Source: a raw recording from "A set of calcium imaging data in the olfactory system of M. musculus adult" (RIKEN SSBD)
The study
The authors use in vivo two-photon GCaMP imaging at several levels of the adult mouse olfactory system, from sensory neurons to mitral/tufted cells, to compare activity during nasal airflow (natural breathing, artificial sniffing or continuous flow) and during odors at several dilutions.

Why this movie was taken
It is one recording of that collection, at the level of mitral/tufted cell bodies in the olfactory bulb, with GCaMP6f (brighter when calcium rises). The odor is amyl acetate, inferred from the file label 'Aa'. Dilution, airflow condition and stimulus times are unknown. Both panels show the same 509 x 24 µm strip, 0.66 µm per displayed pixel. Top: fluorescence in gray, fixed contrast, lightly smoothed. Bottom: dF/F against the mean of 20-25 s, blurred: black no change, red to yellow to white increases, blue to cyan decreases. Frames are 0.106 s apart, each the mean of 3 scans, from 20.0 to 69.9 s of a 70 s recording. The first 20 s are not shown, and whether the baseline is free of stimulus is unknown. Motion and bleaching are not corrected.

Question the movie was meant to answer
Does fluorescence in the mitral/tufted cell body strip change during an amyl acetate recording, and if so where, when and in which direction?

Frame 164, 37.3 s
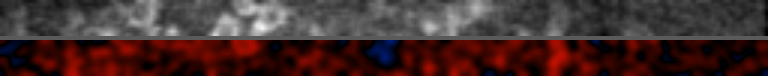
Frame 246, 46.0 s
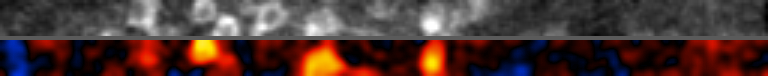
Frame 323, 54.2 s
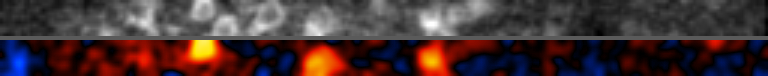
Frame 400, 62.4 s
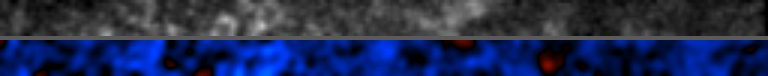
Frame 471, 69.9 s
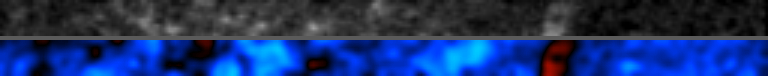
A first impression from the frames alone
Early responders flip from excitation to suppression at offset while an inhibited region recovers and slow cells stay on. Near 55 s the two early sites drop within half a second to 20-25% below baseline, while the soma touching the smaller ring still holds about +60% at 56 s and the strip's end, held 15-17% low, recovers with its 0.60 s swing. Adjacent opposite changes argue against a plain focus shift. Inverted offset responses have been reported in the mouse bulb. Inference: lasting granule-cell inhibition, after-hyperpolarization or reduced receptor input silences early cells, and ongoing firing of the slow cells could help recruit that inhibition.

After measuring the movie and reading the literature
Two odor-excited sites fall below baseline at offset
When a probable odor pulse ended in this one recording, two of three structures that had brightened quickly fell about a quarter below their resting brightness for some nine seconds, while two slow cells, one of them touching the smaller ring, stayed bright for seconds longer; the cause is untested.

What cannot be settled comes first: there are no valve times, blank trial, repeats or inert marker, so 'odor offset' at 55 s is inferred and the cause is untested. One test I ran came out against a claim I had wished to make (below).

The first reader saw two fast odor responders turn from brighter to darker than rest. The pixels bear this out in 2 of 3 compact early structures, in one trial. I inverted the color map to recover dF/F. The smaller ringed soma and the bright structure left of it rise at 43.5 s and step down at 55.3 s, cross baseline at about 55.1 s, reach -20% by about 56 s, bottom at -28% near 58-59 s and return at 64 s with an overshoot. The full drop takes 1-1.5 s, not half a second. The soma touching the ring is still +61% at 56-57 s, and the left end climbs from -19% to -6%. The third early structure, x~430, falls too but stays at +12%.

Is it optics? The early dip probably is not. Across the strip, 11 of 189 tiles show step, undershoot and recovery, all in the two sites. Neighbors are flat from 53 to 58 s, and the lateral drift remains when both sites have recovered. From 58 s most structures dim; relative to the larger ring the late dip is only 2-5 points, so its depth then is uncertain.

In these two sites the 1.67 Hz swing falls to about 0.4 of its pre-odor size. I first read this as selective. Testing every tile showed otherwise: 47 of 159 others also fall below their own pre-odor minimum, with a median of 0.76. The loss is stronger in the sites but not unique to them.

'Early versus slow' is not a rule here. The two slow cells are dim at rest, so an undershoot could hardly be seen in them; tonic versus silent explains as much. Reduced receptor or glomerular drive, lasting inhibition and after-hyperpolarization remain open. Published suppression usually accompanies lower glutamate drive, yet nerve block in rats left spontaneous firing unaltered. That slow cells recruit inhibition is conjecture: they are back by 60.4 s, about 4 s before the dip ends.

Inverted responses after odor, including excitation turning to suppression, are reported for mouse mitral/tufted glomerular dendrites (PMC13066794). What is left is a soma-level example. The source paper could not be opened.

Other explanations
1) Focus or tissue movement produces the dip. For: real dimming of most structures at 58-62 s, lateral drift since odor onset, strip-wide event at 67.5 s; axial shift cannot be measured in one plane. Against: local step at 55-58 s, opposite change at left end, recovery with lateral shift unchanged. ~0.08 for the early dip; it probably supplies much of the 58-62 s depth.
2) Baseline or bleaching. Against: pre-odor traces stay above -6%; both sites overshoot at 64-66 s. ~0.02.
3) 'Early cells flip, slow cells do not' as a cell-class rule. Against: 1 of 3 compact early structures does not; 58 of 70 fast tiles lie outside the undershooting set counted in the two sites. The 2 slow somata are dim at rest (gray F0 0.18-0.26 versus 0.37-0.47), so there is little to lose: tonic versus silent is an equal account. Rule as stated ~0.12.
4) Neuropil or out-of-focus light. Against: x~172 and x~270 are unchanged at 55-57 s. ~0.05.
5) Weaker breathing or airflow after offset. For: median swing over other tissue falls to 0.76 of pre-odor, so some general reduction is real, though it may be dimming. Against: it is still there at x~430, x~470 and left end. Sole cause of the dip ~0.07.
6) Slow indicator kinetics explain the +60% hold of slow cells. Against: half-times 2.6-2.8 s are longer than usual GCaMP6f decay (established knowledge), but large loads decay slowly. ~0.2.

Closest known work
NEAREST: PMC13066794 (passages read): Thy1-GCaMP6f mouse mitral/tufted glomerular dendrites; OFF patterns anticorrelated with ON for seconds; names transition from ON excitation to OFF activation or inhibition, suppression after offset, rebound. Same: sign inversion at offset and persistence. Differs: glomerular trial averages, 5-s odors, no somata. Left as new: a soma-level single-trial example only.
PMC8059884 (passages read): mitral/tufted suppression usually accompanies glutamate falling below baseline, attributed to reduced drive; scored mainly during odor.
PMC3578271 (passages read): juxtaglomerular OFF responses and INHIBITED responses that recover at offset, like the left end; other cell class.
PMC4219419 (passages read): slow temporal modulation in mitral cells; the passages read do not describe an offset undershoot.
PMC3610170 (passages read): apparent offset responses can come from sniff bursts in awake mice.
PMC3166066 (passages read): lidocaine on the olfactory nerve did not alter spontaneous unit activity in rats, which counts against simple loss of receptor drive.
PMC5719977 (passages read): adaptation to long odors in mitral cells.
PMC4463813 (abstract only): after-hyperpolarization in mitral cells.

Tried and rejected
Selective swing loss: my hand-picked ROIs suggested it; the all-tile test did not bear it out, and x~270 itself falls below its pre-odor minimum in windows starting at 57-61 s (2.1-3.8 against 4.1), as do both slow cells from 58 s. Claim withdrawn. The low swing in the two sites is robust to fit frequency 1.6-1.75 Hz.
Percentages from the gray panel (about -45%) were inflated by the display black level; replaced by color-map values. Unstable sigmoid fits (slow cells, x~650, x~720, x~470) are not used. Sniff phase was not interpreted. The -16 px registration of the ring at 55.5-57.5 s is a failed match because the ring had almost vanished. A regression on non-responders left -23% at 56.5-58 s, -19 to -20% at 58-60 s, -11 to -14% at 60-62 s; subtracting x~270 leaves -17 early but only -2 to -5 at 58-62 s, so the late depth depends on the reference. 'Stronger early response, deeper undershoot' gives rho -0.28, spatially dependent; not used.
PROCESSING: each frame averages 3 scans (0.106 s) and is blurred by 3 µm; neither can create a 9-s local dip, but both mix neighbors, such as the ring and the slow soma it touches. This would raise the ring, not lower it. Without the first 20 s the baseline cannot be shown to be stimulus-free; it is steady from 20 to 43 s.

